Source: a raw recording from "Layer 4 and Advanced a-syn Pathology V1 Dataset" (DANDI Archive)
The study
Mice received alpha-synuclein preformed fibrils, which seed Lewy-like aggregates, in primary visual cortex (V1), and neuronal calcium was imaged there in vivo months later. The files do not say which mice got fibrils and which, if any, were controls.

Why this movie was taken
It is one of many runs collected to follow activity in layer 4. Live Scnn1a-Cre:GCaMP8s mouse 1807, 3 months after injection, V1, 480 µm deep, two-photon. GCaMP8s, targeted mainly to layer 4 excitatory neurons, brightens when they fire; it does not label aggregates. The run is labelled DG, read as drifting gratings; stimulus times are not stored. Left: fluorescence, fixed contrast. Right: same field, dF/F above each pixel's 30th percentile in this clip, black 0% to white +69%; fine speckle is noise and embossed edges are tissue motion. The clip lasts 59.6 s (150 frames, about 0.4 s apart), from raw frames 842-1441 of 1500 at 10 Hz, four averaged per frame, so fast events are blurred. Frames were rigidly aligned (shifts up to 7 px), smoothed and downsized; bleaching was not corrected. Scale not recorded; the view may be rotated or mirrored.

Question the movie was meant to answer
Which cells in this field, if any, change in fluorescence during the run, when, and are any changes shared between cells?

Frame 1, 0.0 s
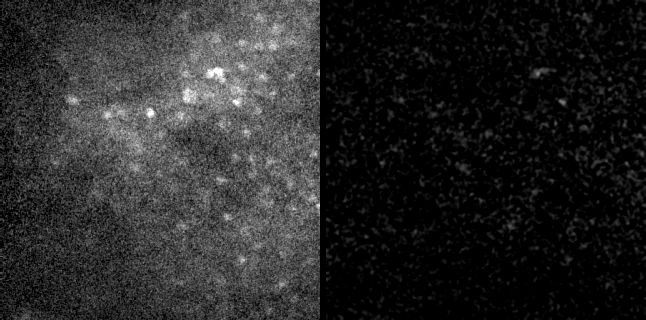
Layer 4 excitatory neurons of mouse V1 receive thalamic input carrying visual signals, as well as input from neighbouring cortical cells, and pass the result mainly to layer 2/3. When one fires, calcium enters through voltage-gated channels and binds GCaMP8s, so its soma brightens with spiking and fades as calcium is cleared. In healthy V1, drifting gratings drive subsets of cells that share a preferred orientation or direction, while running and arousal can raise activity across many cells together. The run can show which neurons are active and whether they act together; without stimulus times or a known injection status, it cannot tie a response to a grating or to alpha-synuclein pathology.

At the start the population is mostly quiet. Scattered somata stand out over a diffuse glow, probably neuropil and out-of-focus cells, yet most of them show no dF/F above the noise. A bright adjoining group of cells, and a compact soma a short distance from it, are faintly above their own baselines, perhaps from modest firing or the tail of an earlier event. The brightest somata need not be the most active, since indicator level and resting calcium also set brightness. The dim patch among the cells may be a vessel's shadow or a region with little label.

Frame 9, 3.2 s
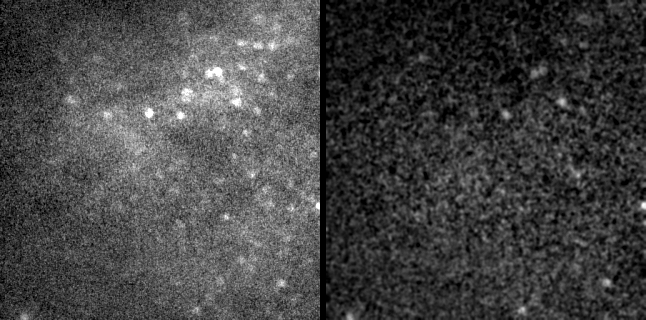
Single layer 4 neurons appear to fire first, and by 3.2 s the increase has become more widespread. One soma of the bright adjoining pair rises at 0.4 s, stays above baseline to about 2.0 s and then weakens. That suggests a burst or sustained firing in that cell, since its neighbour barely follows. A separate soma beyond the dim patch brightens only around 1.6-2.0 s.

From 2.8 s another set rises: the soma beside the dim patch, the compact one near the bright pair and several toward the field's edges, two of them already faintly up at 2.0 s. The diffuse background rises too, as it did briefly at 0.4 s. Shared visual or arousal-related input could raise spiking and neuropil calcium together. However, the background also lifts in sparsely labelled areas, while some faint somata dim and the dim patch loses contrast, so a focal shift or stray light could contribute. Shared firing is therefore not established.

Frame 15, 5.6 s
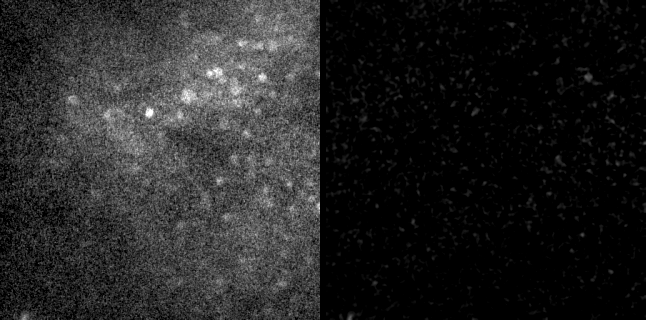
Individual layer 4 neurons keep taking turns while the field-wide rise reverses. The soma beside the dim patch and the compact one near the bright pair lose about half of their increase above their surroundings by 3.6 s and are lost in the background by 4.4 s, which fits brief firing followed by calcium clearance. One member of the bright pair weakens after 4.0 s, but the other stays raised through 4.8 s, so the two neighbours again diverge. A different soma beyond the pair emerges at 4.0 s and peaks at 4.4-4.8 s. The isolated, brightest soma near the dim patch, already slightly raised, jumps at 4.4 s and stays up to 5.2 s, outlasting the falling background, so its change is probably a separate burst. The overlap of these two could reflect common input or chance. A soma cut by the field's edge climbs from 2.8 s to about 50% at 4.0 s, perhaps through prolonged firing, although movement across the edge could add to it.

The background rises again at 4.4 s, then falls nearly everywhere by 5.6 s. Sparsely labelled areas drop too, while the pattern of somata hardly changes, so collected light or blood absorption could contribute alongside any fall in neuropil calcium. The loss of dF/F therefore does not show that all neurons fell silent.

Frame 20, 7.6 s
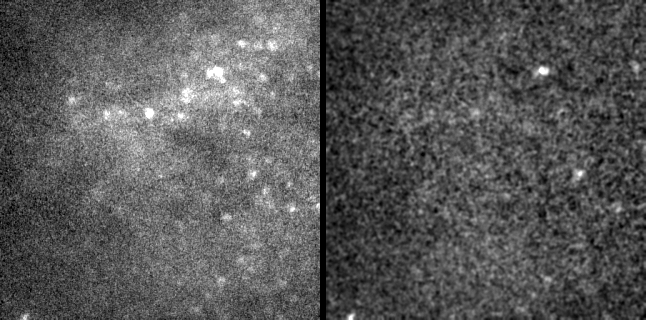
Two layer 4 neurons probably build up firing together from a low point in the population, the far one slightly first. A soma beyond the dim patch is already raised at 6.8 s, when one member of the bright adjoining pair is only emerging, and both are strongest at 7.6 s, about 60-70% above baseline against a background near 20%. Because each rises well above its surroundings over several frames, calcium is probably building up during sustained firing. The pair's other cell rises too, by about half as much above its surroundings, so the drive differs in strength between neighbours without excluding either. The isolated bright soma is about 20 points above its surroundings at 7.2 s and keeps that margin at 7.6 s, so it is probably active as well, though harder to see against the brighter field.

The background stays low to 6.4 s, then climbs, reaching sparsely labelled areas too. The dim patch keeps its contrast and the pattern of somata stays the same, so a focal shift is an unlikely cause; neuropil calcium, light collection or blood absorption remain possible. A shared visual or arousal-related input would fit onsets that overlap with this rise, but two overlapping onsets do not establish it.

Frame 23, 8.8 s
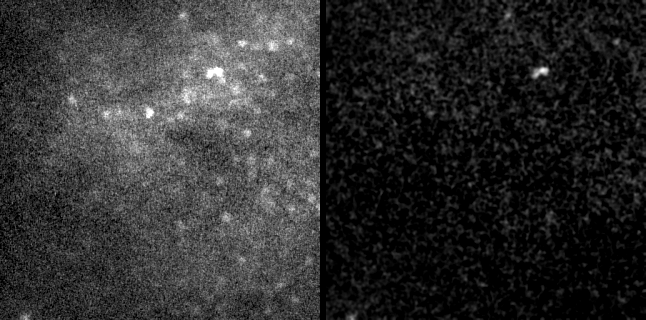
The two cells of the bright adjoining pair are probably active together, while most of the field falls. The stronger cell declines only slowly from its 7.6 s peak and is still near 57% at 8.8 s, which suggests continued firing. Its neighbour, already raised at 7.6 s, holds at 42-48% as the background drops away, so its increase is not simply part of the field-wide rise and stands out most clearly at 8.8 s. The close overlap could reflect shared input or local excitation; light spreading from the stronger cell might add a little to its neighbour.

The soma beyond the dim patch weakens by 8.0 s, is faint at 8.4 s and lost by 8.8 s. Its rise outlasted the background's by little, but at its peak it far exceeded its surroundings, so brief firing followed by calcium clearance remains the simplest reading.

The steepest background loss, between 8.4 and 8.8 s, includes sparsely labelled areas. The pattern of somata does not change with it, so a change in collected light or blood absorption is more likely than a focal shift to be contributing, alongside any fall in neuropil calcium.

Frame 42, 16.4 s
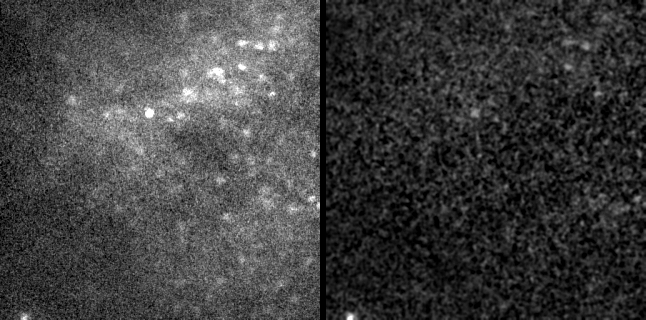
Layer 4 activity flares again in the bright pair and then passes to other neurons, with different durations suggesting selective drive. The stronger pair member falls to about 28% at 9.6 s, then climbs to about 63% at 10.8 s, as a second burst would produce, while its neighbour stays near 30% and has faded by 12.0 s, apart from a short return around 12.8 s. The stronger cell is weak by 14.0 s, slightly stronger at 14.8-15.2 s and near background at 16.4 s.

The isolated bright soma stands out at 12.8 s, weakens to 14.0 s, then returns at 14.8-15.2 s alongside the soma beside the dim patch. That neighbour has faded by 16.4 s, while the isolated one stays modestly raised. Two separate bursts are plausible, and the overlap could be shared input or chance. Beyond the pair, one soma peaks near 45% at 12.4-13.2 s and a compact one at 16.0 s, each on its own schedule.

The soma cut by the field's edge rises to about 60% three times, at 10.8, 12.4 and 15.6-16.4 s, with partial falls between, perhaps through repeated firing, although movement across the edge could contribute.

The background is low at 14.4 s and higher by 15.6-16.4 s, even where label is sparse, so light collection or blood absorption still competes with a population-wide calcium rise.

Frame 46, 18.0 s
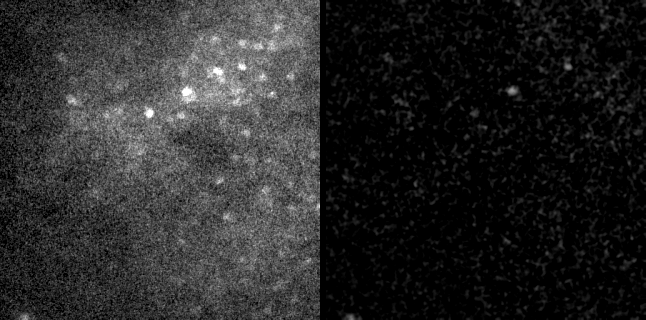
One layer 4 neuron, lying between the isolated bright soma and the bright pair, probably fires a burst while most of the field sinks. It is faint in dF/F at 16.8 s, stands out at 17.2 s, peaks at 17.6 s near 47% and is weaker by 18.0 s, as if calcium entry has slowed and clearance is taking over. Because it rises against a falling or low background, a field-wide change cannot explain it, though its lopsided outline suggests that slight tissue motion may distort its size.

The isolated bright soma stays raised through 17.6 s and fades by 18.0 s, so its activity overlaps the burst but starts earlier, which argues against a single shared onset. The compact soma on the far side of the pair dips at 17.2 s and recovers to about 25% as these two decline, while the pair shows no clear increase.

The edge soma falls from about 62% to 37% at 16.8 s, holds there to 17.6 s and is lower at 18.0 s. The plateau suggests weaker firing that continued for a while; movement across the edge could also step its brightness. The background loss again includes sparsely labelled tissue, so it does not establish population silencing.

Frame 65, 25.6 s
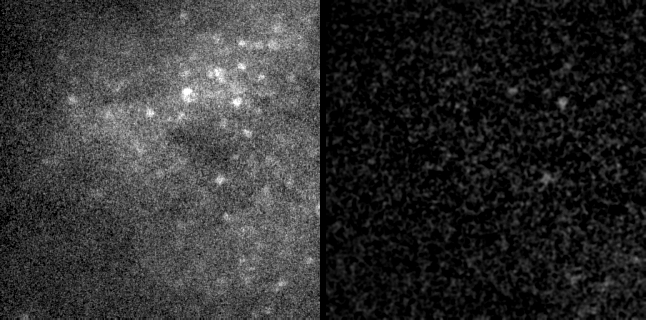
Layer 4 activity turns over quickly, passing from cells around the bright pair to a loose group around and beyond the dim patch. The compact soma on the far side of the pair, already raised, is strongest at 20.0-20.4 s, about 50% against a background near 8%, so a burst is probable; by 21.6 s its increase is nearly gone. Two somata beyond the dim patch rise together at 19.6 s, when the background also peaks.

At 21.6 s a soma bordering the dim patch on the side away from the isolated cell and at least two farther away are raised together while the background is low. From 22.4 to 23.6 s the two somata that rose at 19.6 s are up again, with another well beyond them. Recurrence of the same cells suggests shared drive. However, the isolated bright soma drops below its usual brightness from about 22 s and the pattern of somata around it becomes less sharp, so a shift of the imaged plane could be favouring some cells.

The cell that burst at 17.6 s is active again at 24.4-24.8 s and weakening by 25.6 s, when a soma near the field's edge beyond the pair has just faded. The soma bordering the patch builds to 24.0 s and has lost most of its increase by 25.6 s, while the compact one between pair and patch has brightened, suggesting sparse, staggered firing.

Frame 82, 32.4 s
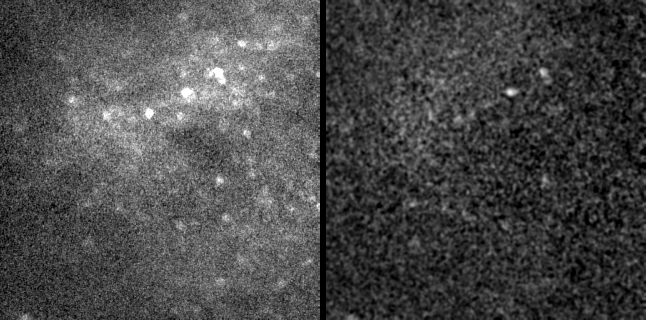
Layer 4 neurons keep firing in a shifting sequence, and one just past the dim patch stays active through most of it. That cell is raised from 25.2 s onward in repeated bouts, reaching about 40% at 28.0-28.4 s, 47% at 29.6 s and 53% at 30.8 s, and is weaker but still up at 32.4 s. A soma near the field's edge starts at 26.0 s, stands out near 43% at 26.8 s and declines over nearly two seconds, slowly enough to suggest tapering spikes rather than a single brief burst.

The cell that burst at 17.6 s peaks at 28.4 s, nearly fades by 30.0 s and returns. Between 30.0 and 30.4 s it, the soma past the patch and the compact one between pair and patch all jump to more than 40%, while the background rises only a little. This is the clearest sign yet of shared drive, but the group does not last: the compact cell is gone by 32.0-32.4 s, when one pair member has joined the first cell.

The isolated bright soma is dim at 26.8 s and recovers by 28.8 s with little dF/F, as a returning focal plane would produce. The whole field rises near 19.6, 24, 28.4 and 32.4 s, about 4 s apart, and repeated stimulation, or anything else paced at that interval, could drive such swings.

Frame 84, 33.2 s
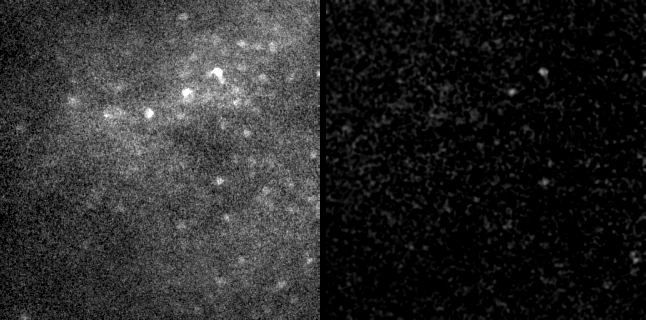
Two layer 4 neurons near each other are probably active together and peak together, while the rest of the field sinks. The cell that burst at 17.6 s holds near 46% from 32.4 to 32.8 s although the background is falling, so it stands farthest above its surroundings at 32.8 s, then declines by 33.2 s, as expected if spiking slows and calcium is cleared. One member of the bright pair climbs from 43% to 56% by 32.8 s, so its rise probably reflects added firing; it too has weakened by 33.2 s. Its neighbour barely follows, so the drive is selective within the pair, and light from the active cell does not spread far enough to mimic it there. Matching peaks in the two active cells could come from partly shared input, or from chance.

The soma past the dim patch stays faintly raised throughout, and another near the field's edge appears at 32.4 s, peaks at 32.8 s and persists weakly, so activity is not confined to the bright cells.

The background drops unevenly, lingering a little at 32.8 s near the isolated bright soma before fading by 33.2 s. Decaying local neuropil calcium could explain that lag, but the near-global loss within 0.8 s also fits a change in collected light or blood absorption.

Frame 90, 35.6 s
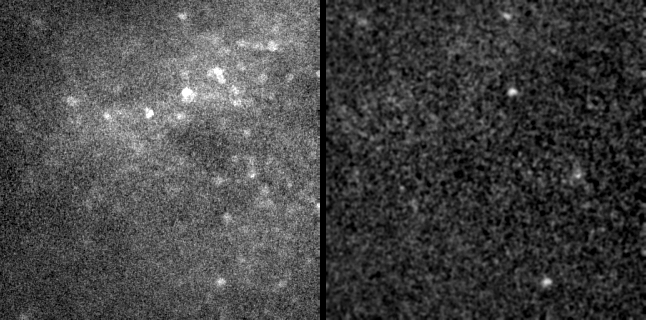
One layer 4 neuron, the cell that burst at 17.6 s, takes over as the most active while its recent partner falls silent. Its dip at 33.2 s was only a pause: it is rising again between 33.6 and 34.0 s, when the background is lowest, is strongest at 35.2 s near 58% and is still high at 35.6 s. This build-up over more than a second suggests repeated spiking adding calcium faster than it is cleared. The pair member instead fades steadily to near background by 34.8 s, so the two cells are not locked to one shared drive.

A distant soma well beyond the dim patch appears at 35.2 s and reaches about 48% at 35.6 s, together with a soma nearer the patch. These two were also raised together at 22.8-23.6 s, so a shared input to both is more likely than chance overlap, though not proven. One at the opposite edge also stands out by 35.6 s. The background rises across sparsely labelled tissue too, and the isolated bright soma dims meanwhile, so a small focal shift may still be flattering some of these cells.

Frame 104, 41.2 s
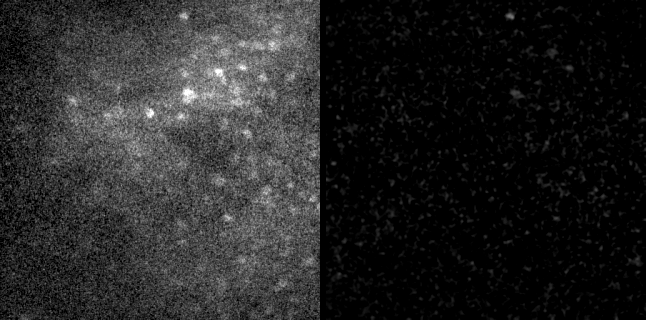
One layer 4 neuron, the cell that burst at 17.6 s, probably keeps firing in repeated bouts for several more seconds, then winds down. It is weakest at 36.0 s, strong again at 37.2-37.6 s, lower at 38.0-38.4 s and back near 65% at 39.2 s, as if renewed spiking refills calcium between partial clearances, although slight movement could deepen the dips. It is weaker at 40.0-40.4 s but still well above the raised background, and faint by 41.2 s, so its decline is best explained by slower firing and calcium clearance.

Other cells join and leave around it. The distant soma and the one nearer the patch fade by 36.4-36.8 s and return together by 39.2-39.6 s, the nearer one reaching about 50%, with the soma beside the dim patch near 39%. The nearer soma had also peaked at 7.6, 19.6, 23 and 35.6 s, intervals close to multiples of 4 s, as a response to a repeating event would be. One edge soma peaks at 36.4 s, fades, and is raised again at 40.4-40.8 s, also about 4 s later. The persistent cell shows no such rhythm, so its drive probably differs from theirs.

Between 40.4 and 41.2 s nearly the whole field falls, including sparsely labelled tissue, while many somata stay sharp, so population silencing is not shown.

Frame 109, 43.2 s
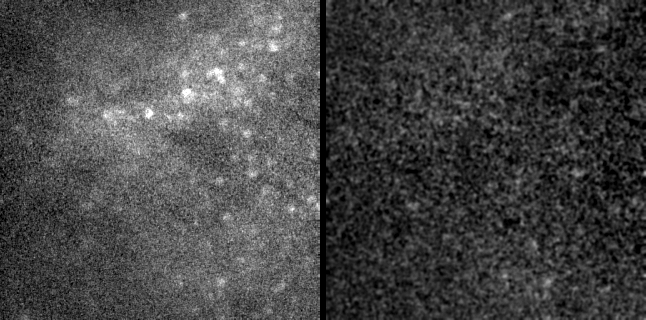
The last strongly raised layer 4 neurons fall silent or nearly so, and the field then brightens broadly with modest increases in a few distant cells. The cell that burst at 17.6 s was not finished at 41.2 s: it stays modestly raised to 42.0 s, against a low background, and is nearly lost by 42.4 s. Low residual firing followed by calcium clearance would fit. An edge soma fades by 42.0 s, on its own schedule.

From the trough at 42.4 s, the background climbs first in the sparsely labelled tissue beyond the dim patch, then almost everywhere by 43.2 s. A soma next to the isolated bright one rises faintly at 42.8 s but does not stand out afterward. By 43.2 s the distant soma and the one nearer the patch, which were active together at 39.6 s, are both up again at 31-37%, and the edge soma has returned to about 32%, each 15-20 points above its surroundings. Their return about 4 s after the previous rise suggests a shared, repeating input. The background swing beginning where label is sparse does not favour any one cause: neuropil calcium with a spatial lag, light collection and blood absorption all remain possible.

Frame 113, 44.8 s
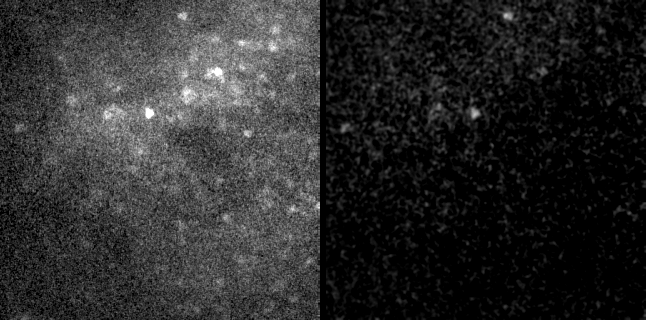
Several layer 4 neurons probably begin firing again within about a second of a quiet low point, each with its own timing. At 44.0 s no soma is strongly raised. By 44.4 s a soma near the field's edge, beyond the bright pair on the side away from the dim patch, is the strongest in the field at about 55%. It falls to 35% at 44.8 s, but so does the background, so it keeps nearly the same margin above its surroundings and has probably not stopped firing. Its earlier rises, near 24.4, 36.4 and 40.4 s, were also about 4 s or a multiple of 4 s apart, which suggests a repeating input. One pair member rises at 44.4 s and stays modestly raised. The isolated bright soma stands out at 44.8 s, as the background falls, so a field-wide rise cannot explain its increase.

Such closely spaced onsets could reflect shared input. The background also jumps at 44.4 s and drops by 44.8 s, in sparsely labelled tissue too, and several faint somata beyond the dim patch fade with it. A small focal shift could therefore exaggerate the apparent grouping, although it would not by itself produce a regular interval.

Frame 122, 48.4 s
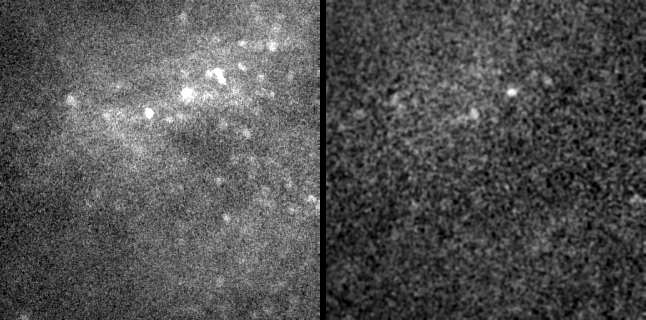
Layer 4 activity passes from the isolated bright soma to the cell that burst at 17.6 s, which appears to fire again within a second. The isolated cell reaches about 48% at 45.2 s against a very low background, then declines to about 17% by 46.0-46.4 s, as expected if spiking slows and calcium is cleared. The edge soma fades over the same second. The successor is barely detectable at 46.4 s, clear at 46.8 s and the strongest cell at 47.2 s, near 58%. One pair member gains slightly at 46.8-47.2 s and the other does not, so the drive is strong in one cell and weak or absent in its neighbours.

The isolated cell recovers to about 33% at 47.2 s, so a brief common input to both is possible, but their main activity is separate in time. The successor is lower at 48.0 s and higher at 48.4 s, but the background jumps too, so renewed firing is not required. A soma in sparsely labelled tissue stands out at 47.2 s, perhaps briefly active. The outlying soma raised from 48.0 s has a dark edge by 48.4 s, so movement may explain it.

The final background rise is strongest around the isolated soma, as local neuropil calcium would produce, yet it reaches sparse areas too, leaving light collection or blood absorption as competing explanations.

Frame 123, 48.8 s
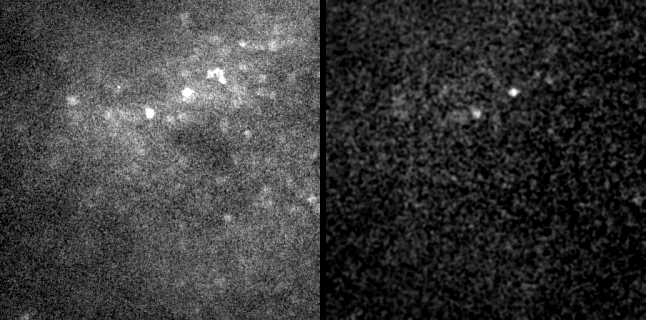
Two layer 4 neurons hold their calcium up while the rest of the field drops, so their activity probably does not depend on the field-wide rise at 48.4 s. The cell that burst at 17.6 s stays near 62% at 48.8 s although its surroundings have lost almost half their rise, so it now stands farther above them; this makes renewed firing after its 48.0 s dip more likely, though still unproven. The isolated bright soma keeps a smaller increase, which continued spiking or slow clearance could sustain. Their overlap allows for shared input, but their separate onsets argue against a single common trigger. A third soma adjoining the bright pair, on the side nearer the dim patch, is also modestly raised at 48.4 s and keeps its margin at 48.8 s, while one pair member stays at or below its surroundings, so the drive still looks selective within this cluster.

The background falls within 0.4 s, most deeply beyond the dim patch, where several faint somata also fade or vanish, while a faint glow lingers beside the isolated cell. Local neuropil calcium could explain that glow, but the wider loss does not show population silencing. The outlying soma also largely fades, leaving movement or a brief event possible.

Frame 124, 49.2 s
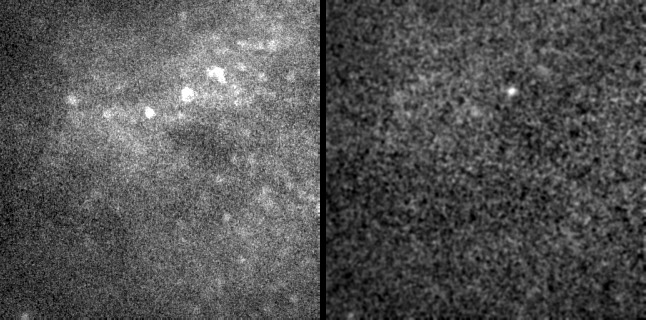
The cell that burst at 17.6 s keeps its calcium high while the isolated bright soma loses about half of its increase, so the two neurons' overlapping activity is diverging. The first remains the only strongly raised soma at 49.2 s, near 59%, as continued spiking or slow clearance after the recent burst would produce. The isolated cell sinks to a faint, diffuse rise even though the background is climbing, which fits slower firing and calcium clearance. In the bright pair one member gains only a faint, smeared increase, again favouring selective drive.

The background rebounds almost everywhere within 0.4 s, including sparsely labelled tissue. At the same time, the soma beside the dim patch and a small one beyond the isolated cell fade from view, and an outlying soma becomes a streak. Slight movement therefore probably affects individual cells here and may exaggerate the isolated cell's loss. The rebound itself could reflect neuropil calcium, light collection or blood absorption; a population-wide spiking response is not shown.

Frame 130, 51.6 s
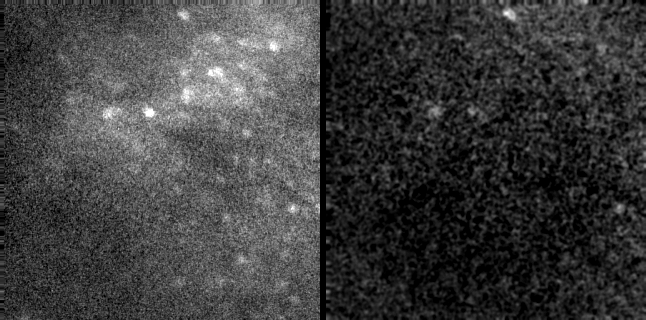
Layer 4 activity leaves the cell that burst at 17.6 s and passes to a small group beside the isolated bright soma. The first cell is strong at 49.2 s but at 49.6 s has lost about two-thirds of its margin over its surroundings. Spiking has probably stopped, but the soma also dims and blurs over the next second, so a focal shift may exaggerate its decline.

The soma next to the isolated one, on the side away from the dim patch, builds from 49.6 s and is strong from 50.4 to 50.8 s, near 55%, then fades through 51.6 s, as a roughly one-second burst followed by calcium clearance would produce. An immediate neighbour joins from about 50.0 s and peaks at 50.4 s, perhaps through shared local input. A soma beyond the dim patch is raised from 50.0 s and briefest and clearest at 50.8 s.

By 51.6 s two somata near different edges are raised as the background falls, one of them near 53%. Separate bursts are possible, but tissue displacement was growing from 50.4 s and the pattern of somata was becoming less like that earlier in the run, so the imaged plane had probably moved and could have brought them into view.

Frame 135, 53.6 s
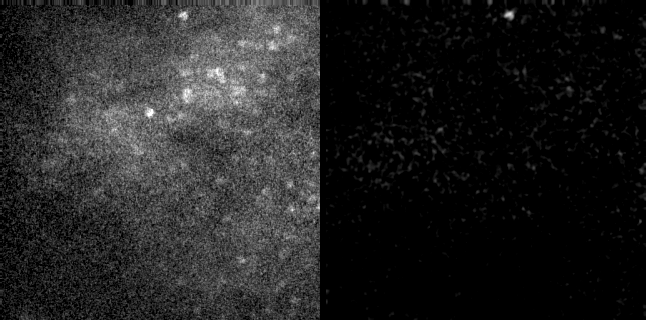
One layer 4 neuron near the field's edge is probably still active as the rest of the field sinks. This soma, already raised at 51.6 s, weakens at 52.8 s, is strongest at 53.2 s near 66% and remains high at 53.6 s. Its persistence makes repeated firing more likely than a brief movement artefact, although the imaged plane has shifted and focus changes could cause some of its dips.

The other edge soma is lost by 52.4 s. The cells beside the isolated bright soma fade to baseline by 53.2 s, as ending spikes and calcium clearance would produce, and by 53.6 s they have also dimmed in raw fluorescence, so they may have partly left focus. A far-edge soma rises briefly at 52.8 s, and one beyond the bright pair rises then and fades through 53.6 s; the latter gains a dark edge that suggests movement.

The background falls steadily from 51.6 s, fastest where label is sparse and beyond the dim patch, and is at its lowest almost everywhere by 53.6 s. Tissue displacement, perhaps with the animal moving, probably contributes, so population silencing is not shown.

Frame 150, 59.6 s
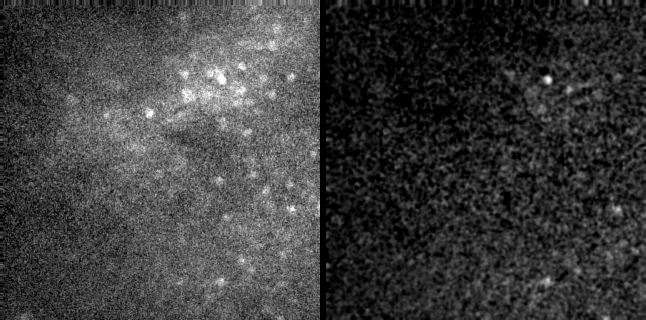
Layer 4 activity leaves the edge soma and reaches other neurons in turn, so the run ends as it began, with sparse, changing participants. The edge soma is faint by 54.4 s and gone by 55.6 s, as ending spikes and calcium clearance would produce. By then the third soma adjoining the bright pair, on the side nearer the dim patch, and a soma toward another edge are raised against a low background, so probably firing. A soma beyond the dim patch is up at 55.2 s, strongest at 57.2 s near 56% and lost by 58.4 s, when one nearer the edge stands out.

The third cluster cell holds at 23-37% through 56.8 s, reaches 50% at 57.2 s, falls to about 20% by 58.0 s and is strongest at 59.6 s near 57%, which fits repeated firing. The dark spot beside it is the brighter pair member, now below its usual level. Since the somata have not moved sideways, this probably means the imaged plane has shifted in depth, which could favour the third cell and dim its neighbour. A distant soma appears at 57.2 s, weakens, then returns. As the background rises from 57.2 s, somata in sparsely labelled tissue sharpen, so the new plane could reveal some.

Across the run, several cells probably fire repeatedly and some share a rhythm of about 4 s with the background, but no stable group containing the most active cells is established.

